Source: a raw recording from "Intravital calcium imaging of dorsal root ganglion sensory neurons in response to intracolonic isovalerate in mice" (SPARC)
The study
The authors image the exposed L6 dorsal root ganglion of living, isoflurane-anaesthetised NaV1.8-GCaMP6s mice by confocal microscopy, with the spine stabilised and a catheter in the rectum. They test whether isovalerate (200 µM) in the colon changes sensory neuron activity, and whether serotonin signalling is involved, using the 5-HT3 receptor antagonist alosetron.

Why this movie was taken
It is one of many recordings from male and female mice given isovalerate alone or after alosetron. This mouse is in the alosetron plus isovalerate group; by the protocol, alosetron is given 10 min before isovalerate. Which step this file covers, and when any enema was given, is not recorded. Grey is GCaMP6s in NaV1.8 neurons, brighter when calcium rises. Single panel, 495 frames from 0 to about 1003 s (about 2 s apart, although the dataset text says 1 frame per second); 1.66 µm per pixel. Images are lightly smoothed, gamma 0.7, with one contrast for the whole movie, so brightness cannot be compared between movies. Movement is not corrected, so shifts can mimic intensity changes. The recording was not chosen for its content and may be uneventful.

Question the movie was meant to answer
Does calcium in the ganglion's neurons change during the recording, in which cells, and when?

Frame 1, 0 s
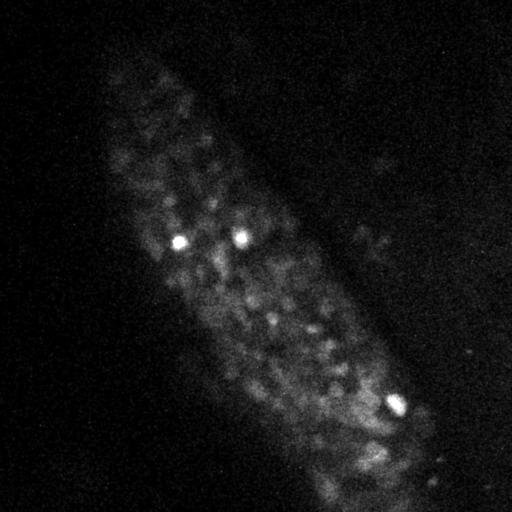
The L6 dorsal root ganglion holds the cell bodies of sensory neurons, each with one axon branch to the periphery and another to the spinal cord. GCaMP6s is restricted to the NaV1.8 lineage, mostly nociceptors. When spikes reach a soma, calcium enters through voltage-gated channels and the sensor brightens within a fraction of a second, then fades over seconds. Only a small minority of L6 neurons are known to supply the colon. In other work, isovalerate stimulates enterochromaffin cells, whose serotonin excites nearby afferent endings through 5-HT3 receptors. Alosetron blocks those receptors, so the experiment asks whether colonic signalling to these somata survives without that route. Whether either drug is already on board here is unknown.

At the start, most neurons are probably at resting calcium: the elongated ganglion is packed with dim, barely resolved somata over a haze that likely includes out-of-focus cells and fibres. Three cells stand far above the rest, two around mid-ganglion and one at its margin. They may be firing, but strong sensor expression or calcium overload in cells injured during exposure would look the same. One frame cannot separate these; a fluctuating signal would favour firing, a fixed one the alternatives.

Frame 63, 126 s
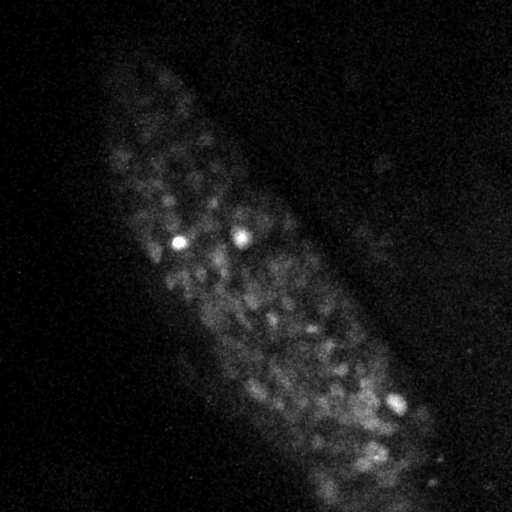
About nine scattered neurons probably fire in this interval, mostly one at a time, while the rest of the ganglion stays near resting calcium. The longest episode is in a small neuron inside the marginal cluster beside the very bright edge cell. Its signal jumps between 16 and 18 s, rises again to a higher peak at 30 s, nearly three times rest, and after a smaller rebound at 48 s is back by about 55 s. Rebounds on a falling signal fit repeated bursts, each admitting calcium before pumps and exchangers have cleared the last. Others brighten for only 2-8 s: a neuron at the near margin (39 s), one toward the dim end (47 s), a small soma between mid-ganglion and the bright end (51 s, weakly again at 116 s) and one at the bright end (87 s). Neighbours hold their place, which argues against movement. In other anaesthetised mice, roughly 5-10% of sensory neurons are active without any stimulus [PMC5898788, PMC11017743], so this may be ongoing activity; nothing here ties it to the colon.

The two bright mid-ganglion cells stay high, but the one nearer the margin sits at the top of the display range, so fluctuations there would be hidden. The edge cell loses at least a fifth of its signal. The surrounding tissue keeps its brightness and has barely moved, so slow calcium recovery in that cell is likelier than bleaching or drift, although a local focus change is not excluded.

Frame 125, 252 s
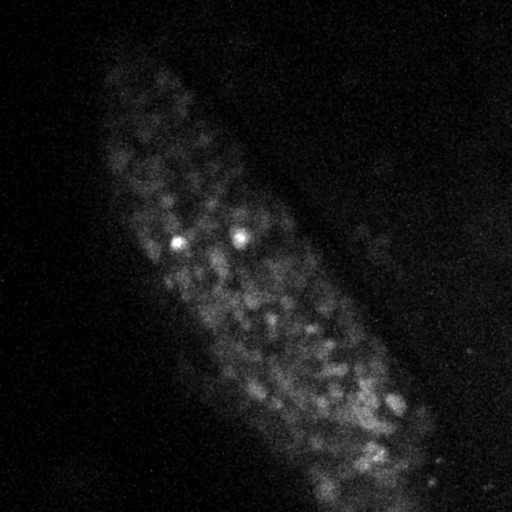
Sparse firing continues in about ten neurons, and at least two that fired earlier fire again. A soma near the ganglion's margin more than doubles at 146 s, with a bright rim and darker centre, as expected of a cytosolic sensor largely excluded from the nucleus, and fades over about 10 s. A neuron close beside it nearly triples at 158 s. The marginal neuron seen at 39 s triples at 164 s, and one at the bright end more than doubles at 197 s. The small soma between mid-ganglion and the bright end bursts at 158, 193 and 231 s, so it is a repeatedly active cell. Neighbours hold their place and brightness, so movement is an unlikely cause. Most of these neurons peak at different times, which suggests independent firing rather than a shared volley.

The edge neuron keeps dimming, to about half its starting signal or less, while the tissue around it does not, which favours slow calcium recovery over bleaching. The ganglion has begun to slide sideways very slowly, but the dimming started before that. Of the two bright mid-ganglion cells, the one nearer the margin drops below the top of the display range for the first time and its partner weakens slightly, so neither signal is fixed.

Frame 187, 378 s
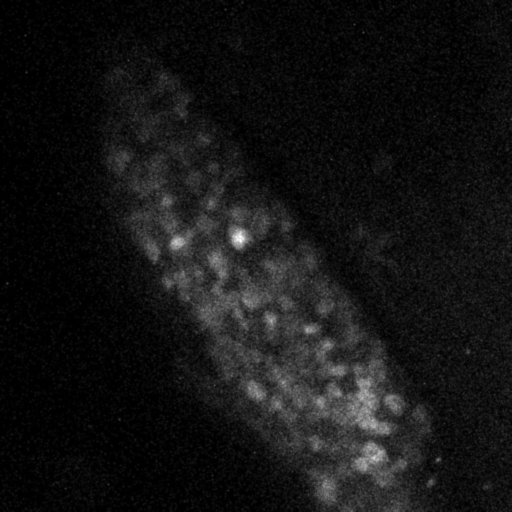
Calcium is probably settling slowly in two of the three neurons that began the recording bright, while sparse bursts continue elsewhere. The mid-ganglion cell nearer the margin fades by more than a third in this interval. The edge neuron also continues to dim, to less than a third of its starting signal, and an uneven, mottled outline is now visible. The other mid-ganglion cell changes little and the tissue as a whole does not dim, so uniform bleaching is a poor explanation, though a small local focus change is not excluded.

A fall over minutes is far slower than GCaMP6s unbinding, so it should follow calcium itself: either tonic firing is waning, or pumps and mitochondria are clearing a load left by earlier activity or surgery. Fixed strong expression alone cannot explain the fading mid-ganglion cell, but could still explain its steadier partner.

About nine neurons fire short bursts. The marginal neuron seen at 39 and 164 s fires again at 260 s, and the repeating small soma bursts at 280 and 331 s. An elongated neuron at the edge of the dense cluster rises by about 70% at 325 s and is back within about 6 s, and a neuron in the dimmer half of the ganglion more than doubles at 349 s. They fire at different times, so nothing here suggests a colon-driven volley.

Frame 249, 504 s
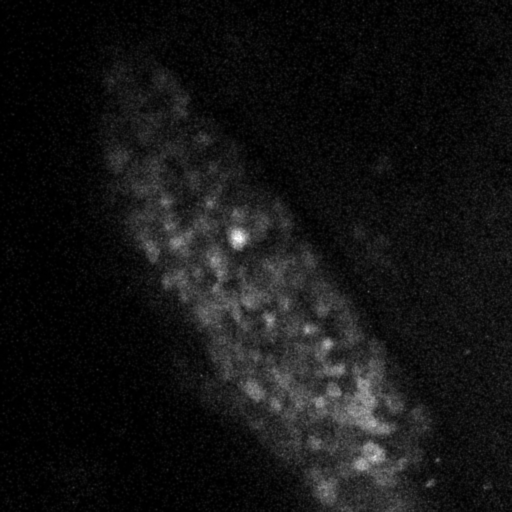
Calcium, or at least its GCaMP6s signal, keeps falling in the two neurons already settling. The mid-ganglion cell nearer the margin is now well under half its starting signal but still stands about twofold above the tissue around it. The edge neuron has sunk to about a fifth and its fall is slowing. Their partner in mid-ganglion stays bright and the surrounding tissue does not dim, so the decline is cell-specific and still fits waning tonic firing or slow clearance of a calcium load. The ganglion has slid a few micrometres sideways, so a local focus change may contribute, especially at the edge.

Bursts continue in about eight neurons. The marginal neuron seen at 39, 164 and 260 s fires its strongest burst yet at 430 s, when two other scattered somata also brighten modestly. One soma among the denser cells toward the bright end rises at 441 s and is back near baseline by 450 s; it, or a cell touching it, fires again at 477 s and stays slightly brighter, from modest calcium or better focus. The repeating small soma bursts at 402, 445 and 502 s, and a neuron at the margin beside mid-ganglion doubles at 467 s and takes more than 8 s to fade. Three cells rising together could be chance when so many fire, and there is no sign of a colonic volley.

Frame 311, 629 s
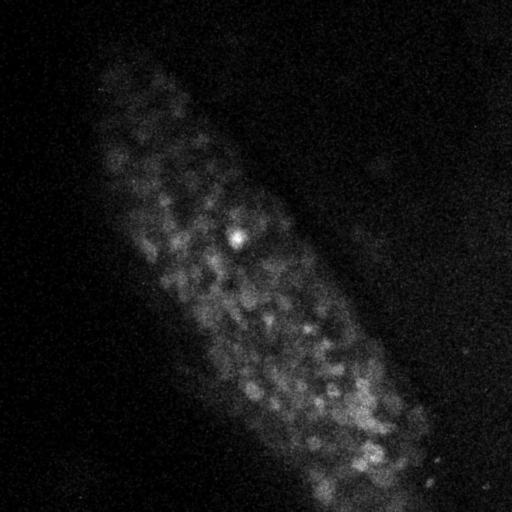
Sparse firing continues, and one stronger burst involves more than one cell. At 569 s a soma in the dense cluster near the bright end nearly triples and takes about 10 s to settle; it had risen weakly at 240 s. Two distant somata, one deep in the ganglion and one at the near margin, rise by about two thirds in the same frame. Shared input is possible, though so few cells could coincide by chance.

Around 540-550 s three structures light up in sequence. The marginal neuron last seen at 430 s goes first, at 540 s, with a second rise at 546 s. The oval soma that fired at 146 s follows, peaking at 544 s. A narrow streak ending beside that soma then brightens at 546-550 s, as the soma fades. The streak stayed dark when the same soma fired at 146 s, and it peaks seconds after it, so it is more likely a separate elongated cell or fibre than the soma's axon.

The repeating small soma bursts alone at 560 and 609 s, keeping up an intermittent rhythm with roughly 35-70 s between bursts.

The persistently bright mid-ganglion neuron holds its level, and most somata barely change. One soma shows a clearer rim around a dark centre, probably from slight refocusing. There is still no ganglion-wide response, and no evidence linking these few cells to the colon.

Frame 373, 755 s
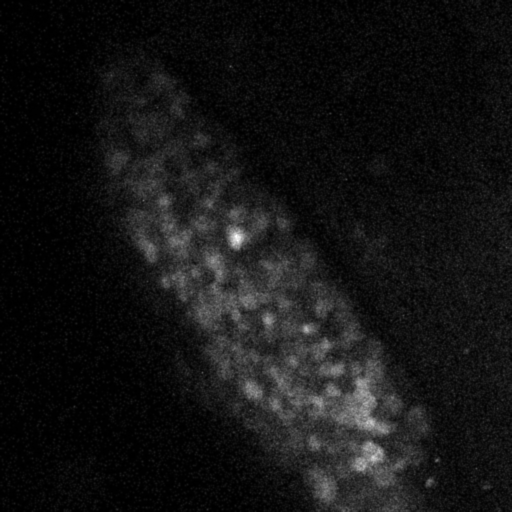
Neurons fire a little more often in this interval, with about fourteen taking part, still mostly out of step. The oval soma near the margin, active at 146 and 544 s, gives its strongest burst: its signal triples at 652 s and takes about 12 s to clear, suggesting more spikes and a larger calcium load. At 658 s the repeating small soma and a neuron touching it rise together, the neighbour about threefold; overlapping light or true co-firing could both explain that. Marginal somata flare at 668 and 684 s, the second about threefold, and the repeating soma bursts again at 721 s.

The elongated neuron at the edge of the dense cluster, which fired at 325 s, fires for longer here. It rises from about 726 s, nearly doubles by 731 s, rebounds at 735 s and is back by about 743 s, which fits at least two bursts in succession. Adjoining cells keep their brightness and position, so movement is unlikely. Its shape could be a soma with the start of its axon, or two overlapping cells.

The bright mid-ganglion neuron is still far above the rest after more than 12 minutes, though it has faded slightly, and looks filled, without a dark nucleus. Calcium-overloaded cells can admit the sensor into the nucleus, so injury is plausible, but blur or strong expression could look the same. Many cells are active, but no colonic volley is detectable.

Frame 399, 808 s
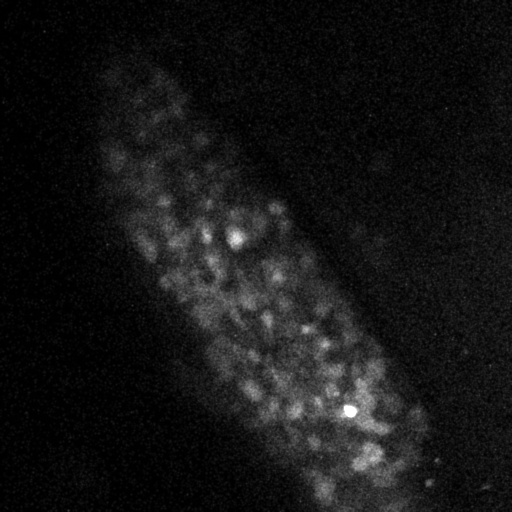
Many scattered neurons have probably fired together, the first clear group response in this recording. At 806 s a few somata are already rising, and by 808 s about fourteen are up, against one or two in a usual frame. The soma in the dense cluster that fired at 569 s more than triples to become the brightest cell in the ganglion, suggesting a strong burst and large calcium entry. A neuron beside the persistently bright mid-ganglion cell rises even more in proportion, about fourfold from a dim baseline. Others lie at the margin beyond it, deeper in the ganglion, along the opposite margin and toward the bright end. The two somata that joined the cluster neuron at 569 s join it again, and more strongly, which favours a recurring shared input over chance.

Before this, firing was sparse: the marginal neuron last seen at 540 s rises threefold at 778 s, as another soma near the margin doubles, and the repeating small soma bursts at 788 s and is back by 794 s.

Parts of the ganglion without responders do not move or brighten at 806-808 s, so movement or refocusing is an unlikely cause. The scatter favours shared input to afferents over spread between neighbours. An enema, rectal distension or body movement could supply it; without stimulus times, neither isovalerate nor a route escaping alosetron can be inferred.

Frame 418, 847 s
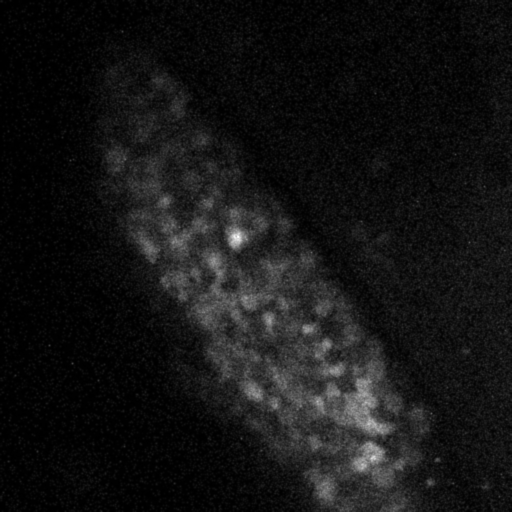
The group response is over within about 20 s: the neurons have probably stopped firing and are clearing their calcium. The strongest responder, in the dense cluster near the bright end, keeps about a quarter of its rise at 814 s, brightens a little again at 816 s and reaches baseline by about 826 s. The neuron beside the persistently bright mid-ganglion cell follows a similar course: still double its resting level at 814 s, slightly up again at 816 s, and back by about 822 s. A matching rebound in two distant cells suggests a second, weaker round of shared firing, though it is small. The return to baseline argues against lasting calcium overload in either cell.

Most other responders, at the margin, deeper in the ganglion and toward the bright end, are near baseline by 814-818 s. This fits short bursts followed by pump and exchanger clearance plus GCaMP6s unbinding. The shared rise and fall supports a brief common input, perhaps mechanical. A sustained chemical drive from the colon would probably outlast this, but a brief response to fluid delivery remains possible.

No second large volley follows by 847 s. Single neurons resume, one near the margin at 820 s and one in the dense cluster at 843 s. The bright mid-ganglion neuron shows no change with the volley.

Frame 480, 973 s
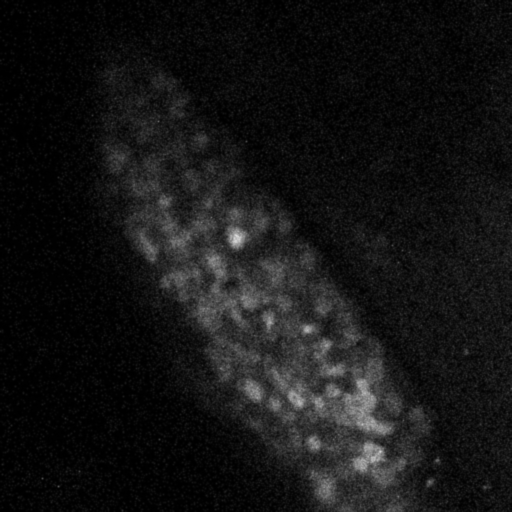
The ganglion has returned to sparse firing, but several neurons fire repeatedly. A small neuron at the near margin, first seen at 786 s, bursts again at 857, 869, 887, 922 and 954 s. The repeating small soma toward the bright end bursts at 889 s, about 100 s after its last, the longest gap so far. The neuron in the dense cluster that opened the recording with bursts at 20-30 s fires again at 853 s and takes about 10 s to fade. A mid-ganglion soma triples at 861 s, and the soma that led the volley rises modestly at 871 s. Together about eleven neurons are active, mostly at different times, with no second volley.

The oval soma between the near margin and the dense cluster, which fired at 146, 544 and 652 s, more than doubles at 893 s and again at 971 s. It is therefore a neuron that fires now and then, and by 973 s it is already fading. A small soma closer to the margin rises slightly at about the same time. With this much background firing, the two may coincide by chance.

The bright mid-ganglion neuron is still far above the rest, though it continues to fade slowly. There is no sustained population response, and nothing identifies these neurons as colonic afferents.

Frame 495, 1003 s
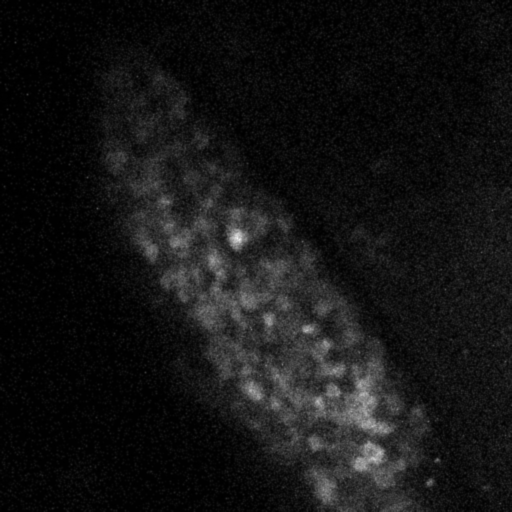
The oval soma near the dense cluster is clearing the calcium of the short burst that peaked at 971 s, and it is nearly back to baseline by 979 s. The small soma closer to the margin also returns to its faint resting level. Adjacent cells keep their place and brightness, so movement is unlikely. A fall within about 8 s of the peak fits a modest calcium load removed by pumps and exchangers as GCaMP6s unbinds. The second cell's rise was small and the oval soma had fired several times before without it, so their pairing is probably chance.

At 981 s the repeating small soma between mid-ganglion and the bright end more than doubles and is back by 989 s. It has now burst about 17 times since 51 s, with gaps of 35-100 s, and it did not join the volley clearly. Its persistence suggests ongoing firing, from its own excitability or from steady peripheral input, rather than a single stimulus. The small marginal neuron that fired repeatedly after the volley is rising again as the recording ends.

The persistently bright mid-ganglion neuron stays high to the end, at least a quarter below its start. The recording closes with sparse, brief firing. The volley near 808 s remains its only clear group response, and without stimulus times it cannot show whether alosetron blocked colonic signalling.

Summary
NaV1.8 sensory neurons in the L6 ganglion report firing through GCaMP6s: spikes admit calcium, and pumps and exchangers then clear it. Most somata stayed near resting levels. Three patterns stood out. Over minutes, two of the three neurons that began bright, one at the ganglion's edge and one in mid-ganglion, faded, the edge cell to about a fifth of its start by 504 s and the mid-ganglion cell to about a third by 629 s. Tissue brightness did not fall, so this probably reflects waning tonic firing or clearance of an earlier load rather than bleaching. The third stayed high while fading slowly. Over seconds, roughly 115 brief transients occurred at nearly 60 sites, mostly out of step. Some neurons fired repeatedly: one small soma about 17 times from 51 to 981 s, a marginal neuron six times, an oval soma five times. At 806-808 s about fourteen scattered neurons rose together; most were near baseline by 814-818 s and the two strongest by about 826 s, after a small shared rebound at 816 s.

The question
The movie answers it largely for when and where. Calcium changes in a minority of neurons: slow falls in two (compare 0, 378 and 629 s), frequent isolated bursts throughout, slightly more often in the second half, and one brief group response. There is no lasting population rise. Outside the volley, bursts coincide no more often than expected by chance. Weak or overlapping cells may be missed or merged. The cause is not answered. Ongoing activity occurs in unstimulated ganglia [PMC5898788, PMC11017743], and a review reports higher basal activity and fewer isovalerate responders in females, with an alosetron effect described for males [PMC13257258]. Brief group rises also appear in another mouse given isovalerate alone and in one given alosetron as well. Without enema times or identified colonic afferents, neither an isovalerate response nor block by alosetron can be inferred.

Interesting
1. The edge neuron's fade begins before the ganglion drifts, while the persistent mid-ganglion neuron stays filled. The first may be recovering from surgical calcium load and the second may be injured. Confidence is low to moderate, because local focus may contribute. A calcium-independent reference fluorophore, z-stacks and a death dye applied after imaging would test this.

2. The volley joins scattered neurons of unequal amplitude, and its leader had fired at 569 s with two cells that joined again at 808 s. This suggests a recurring shared visceral or mechanical input. I am confident in the volley, since responder-free tissue neither moved nor brightened, and moderately confident in the earlier trio. Time-stamped saline enemas and distension with colonic retrograde tracing would test it.

3. One small soma bursts every 35-100 s and takes little or no part in the volley. It may have intrinsic excitability or steady peripheral input. Confidence in the repetition is high, in the cause low. Blocking the nerve with local anaesthetic would silence peripheral input but spare firing that starts in the soma.

